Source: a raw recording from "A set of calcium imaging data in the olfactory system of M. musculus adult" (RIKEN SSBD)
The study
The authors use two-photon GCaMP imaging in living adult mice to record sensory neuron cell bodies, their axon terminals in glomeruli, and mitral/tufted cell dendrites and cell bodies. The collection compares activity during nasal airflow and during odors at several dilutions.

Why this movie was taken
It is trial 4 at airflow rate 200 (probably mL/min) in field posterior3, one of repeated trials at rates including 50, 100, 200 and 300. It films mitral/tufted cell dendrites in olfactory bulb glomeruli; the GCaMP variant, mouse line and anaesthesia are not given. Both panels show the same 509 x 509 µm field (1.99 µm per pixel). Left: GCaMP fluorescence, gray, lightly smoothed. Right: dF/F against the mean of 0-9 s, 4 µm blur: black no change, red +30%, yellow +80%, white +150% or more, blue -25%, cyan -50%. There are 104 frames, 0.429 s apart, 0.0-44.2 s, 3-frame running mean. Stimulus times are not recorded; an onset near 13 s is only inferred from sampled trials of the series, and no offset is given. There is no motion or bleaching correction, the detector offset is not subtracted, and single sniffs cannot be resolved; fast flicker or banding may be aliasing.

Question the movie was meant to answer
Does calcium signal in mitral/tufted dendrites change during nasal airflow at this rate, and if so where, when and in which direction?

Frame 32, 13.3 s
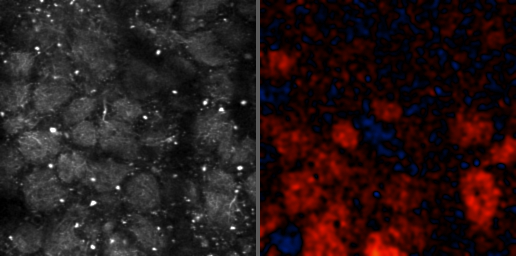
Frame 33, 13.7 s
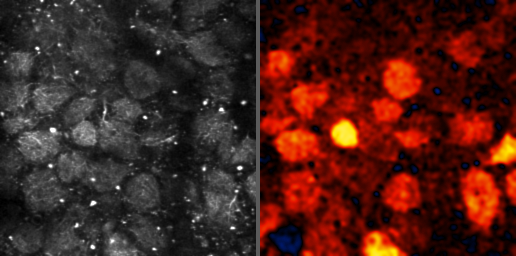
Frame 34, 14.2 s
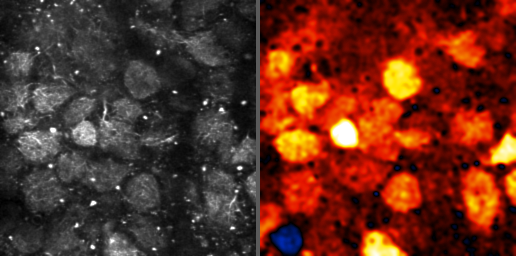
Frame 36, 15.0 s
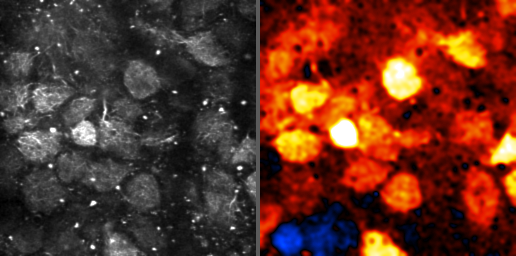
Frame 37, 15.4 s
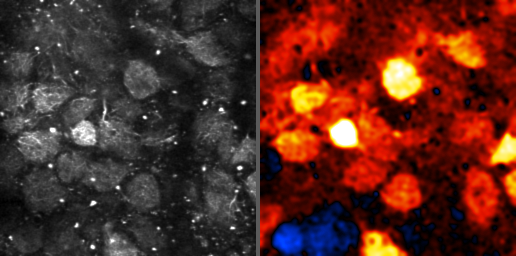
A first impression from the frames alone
Suppression for the whole stimulus, late release and a rebound about 9 s after the presumed offset. Seen: tufts in the corner glomerulus sink to about −21% by 15.0 s, stay there for nearly 10 s, recover rapidly only at 25.7 to 26.6 s, cross baseline near 28.7 s and peak at about +19% at 32.2 s. The notes report the same suppression and rebound in repeats. The release comes 2 to 3 s after the near-border and far-edge channels collapse, nearer the time the small glomerulus falls silent. Inference: the delay is long for calcium clearance or fast GABA-A inhibition, so slow presynaptic inhibition, rebound of tonic input or recovery of the sensory neurons from adaptation are candidates.

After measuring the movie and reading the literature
Airflow quiets one glomerulus, which then overshoots
In one patch of a mouse's smell centre, air flowing through the nose lowered the output cells' calcium signal by about a third and flattened its fluctuations in all six recordings checked, at weak and strong flow alike, and the signal then climbed over several seconds to above its starting level.

Limits first. Everything here comes from one glomerulus in one field, presumably one mouse. There is no flow or breathing trace, no zero-flow control and no sensory-input imaging. The cause is therefore untested, and the probable source paper could not be opened.

In this field most glomeruli brighten when air starts to flow. The corner glomerulus does the opposite in 6 of 6 trials. Its mitral/tufted dendrite signal drops by about a third within two seconds, stays on a flat floor until about 24 s, then returns and overshoots. The first reader's description is right, with two corrections: the depth is nearer -33% if the display offset is small, and across trials the release is a slow ramp from 24 to 28 s, not a late, rapid step.

Processing is unlikely to have made it. The supplied frames are 3-frame running means, 8-bit and gamma-coded, so timing is blurred by about half a second and absolute depth depends on the unknown offset. No dip pixel sits near display black, ROI size does not matter, the tuft pattern is preserved and local movement is at most 0.1 pixel.

Two measurements sharpen the picture. This glomerulus fluctuates more than any other tile at rest, and that fluctuation almost vanishes during the dip in 6 of 6. And the depth stays between -29 and -37% across four flow settings, while four excited glomeruli average +27% at the lowest and +155% at the highest by 19-23 s. Three settings have one trial each.

Inhibition that simply follows the visible excited glomeruli therefore fits poorly, though saturating inhibition or a source outside the field could still do it. Adaptation is unlikely, because no excitation precedes the dip. Loss of a tonic drive while air flows fits best.

One test went against a special rebound. Of 133 separate regions, 23 are also raised at 29-36 s in all trials, and only 4 of those were suppressed; the rest of the field is up 2-7% and covaries with the corner. The corner still exceeds the field by 9 to 21% in 6 of 6, but a shared change after the stimulus probably contributes.

The nearest paper opened reports suppression by inhaled clean air in mitral and tufted cells and some sensory inputs, with washout of nasal odours as a possible cause. Silencing followed by rebound is known for odour-inhibited juxtaglomerular neurons. What remains is the sustained dip with similar depth at four flows and the slow overshoot: a solid observation, and a modest new case of a known kind.

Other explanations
1. Lateral inhibition from activated glomeruli, about 28%. For: the early burst elsewhere is nearly equal at all flows, and a floor could hide graded inhibition. Against: depth and release do not follow the visible excited glomeruli. The neighbour at x 64, y 238 is excited first and its dip ends early in both low-flow trials. Sources outside the field are not excluded.

2. Slow presynaptic inhibition (GABA-B or D2) outlasting the stimulus, about 10%, overlapping with 1. For: the 2-4 s ramp. Against: release begins within about 1.3 s of the OFF marker. Untested.

3. Sensory neuron adaptation as the cause of the dip, under 5%: no preceding excitation in 6 of 6, though an event under about 0.5 s could be missed.

4. A shared change in breathing or arousal after the stimulus as a contributor to the overshoot, about 35%, raised after a check: field +2-7%, 23 of 133 ROIs up, post-stimulus r with field 0.41-0.65.

5. Cell-intrinsic rebound as the cause of the overshoot: possible; a peak about 8 s after inferred offset is slow for a membrane rebound (inference).

6. Focus, motion, hemodynamics, bleaching or clipping, under 3%. No independent blood-volume channel exists.

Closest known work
Nearest: PMC6597857 (opened). Artificial inhalation of clean air suppresses 21 of 231 superficial tufted cells, 2 of 89 mitral cells and some sensory inputs; called the first such report, with washout of the animal's own nasal odours proposed. Same: air-driven suppression of mitral/tufted activity. Differs: single inhalations at 0.25 Hz; the passages read show no flow series and no overshoot. Left as new: in one glomerulus, a sustained dip of about 10 s with similar depth at four flow settings, then a slow overshoot.

PMC3578271 (opened): odour-inhibited juxtaglomerular neurons lose a median 88% of firing, resume rapidly, and 4 of 7 rebound. Same: silencing then overshoot. Differs: odour, cell type, fast resumption.

PMC8059884 (opened): mitral/tufted calcium suppression often accompanies reduced glutamate. Differs: odour.

PMC11908152 (opened): suppression grows with excitation across odour concentration, unlike here.

PMC13116878 (opened): stable glomerulus-specific basal activity. Differs: no airflow step.

PMC8127944 (opened): cites rebound in tufted cells after inhibition. PMC7335155 and PMC3610170 (opened): passages returned did not show this. Economo 2016 was seen only as a citation.

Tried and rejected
- Motion, defocus, duplicate frames, clipping and ROI size as sources: rejected.
- "Late release" as a fixed 2-3 s dead time: rejected; release starts earlier and ramps.
- Overshoot as a signature of suppressed glomeruli: came out against; 4 of the 23 ROIs with a consistent overshoot were suppressed.
- Noisier glomeruli more suppressed as a rule: weak; Spearman -0.15 without the corner, overlapping tiles.
- Flow dependence of overshoot: 300 is largest (+27%) but is one trial, and 200 trial 1 reached +24%. Not claimed.

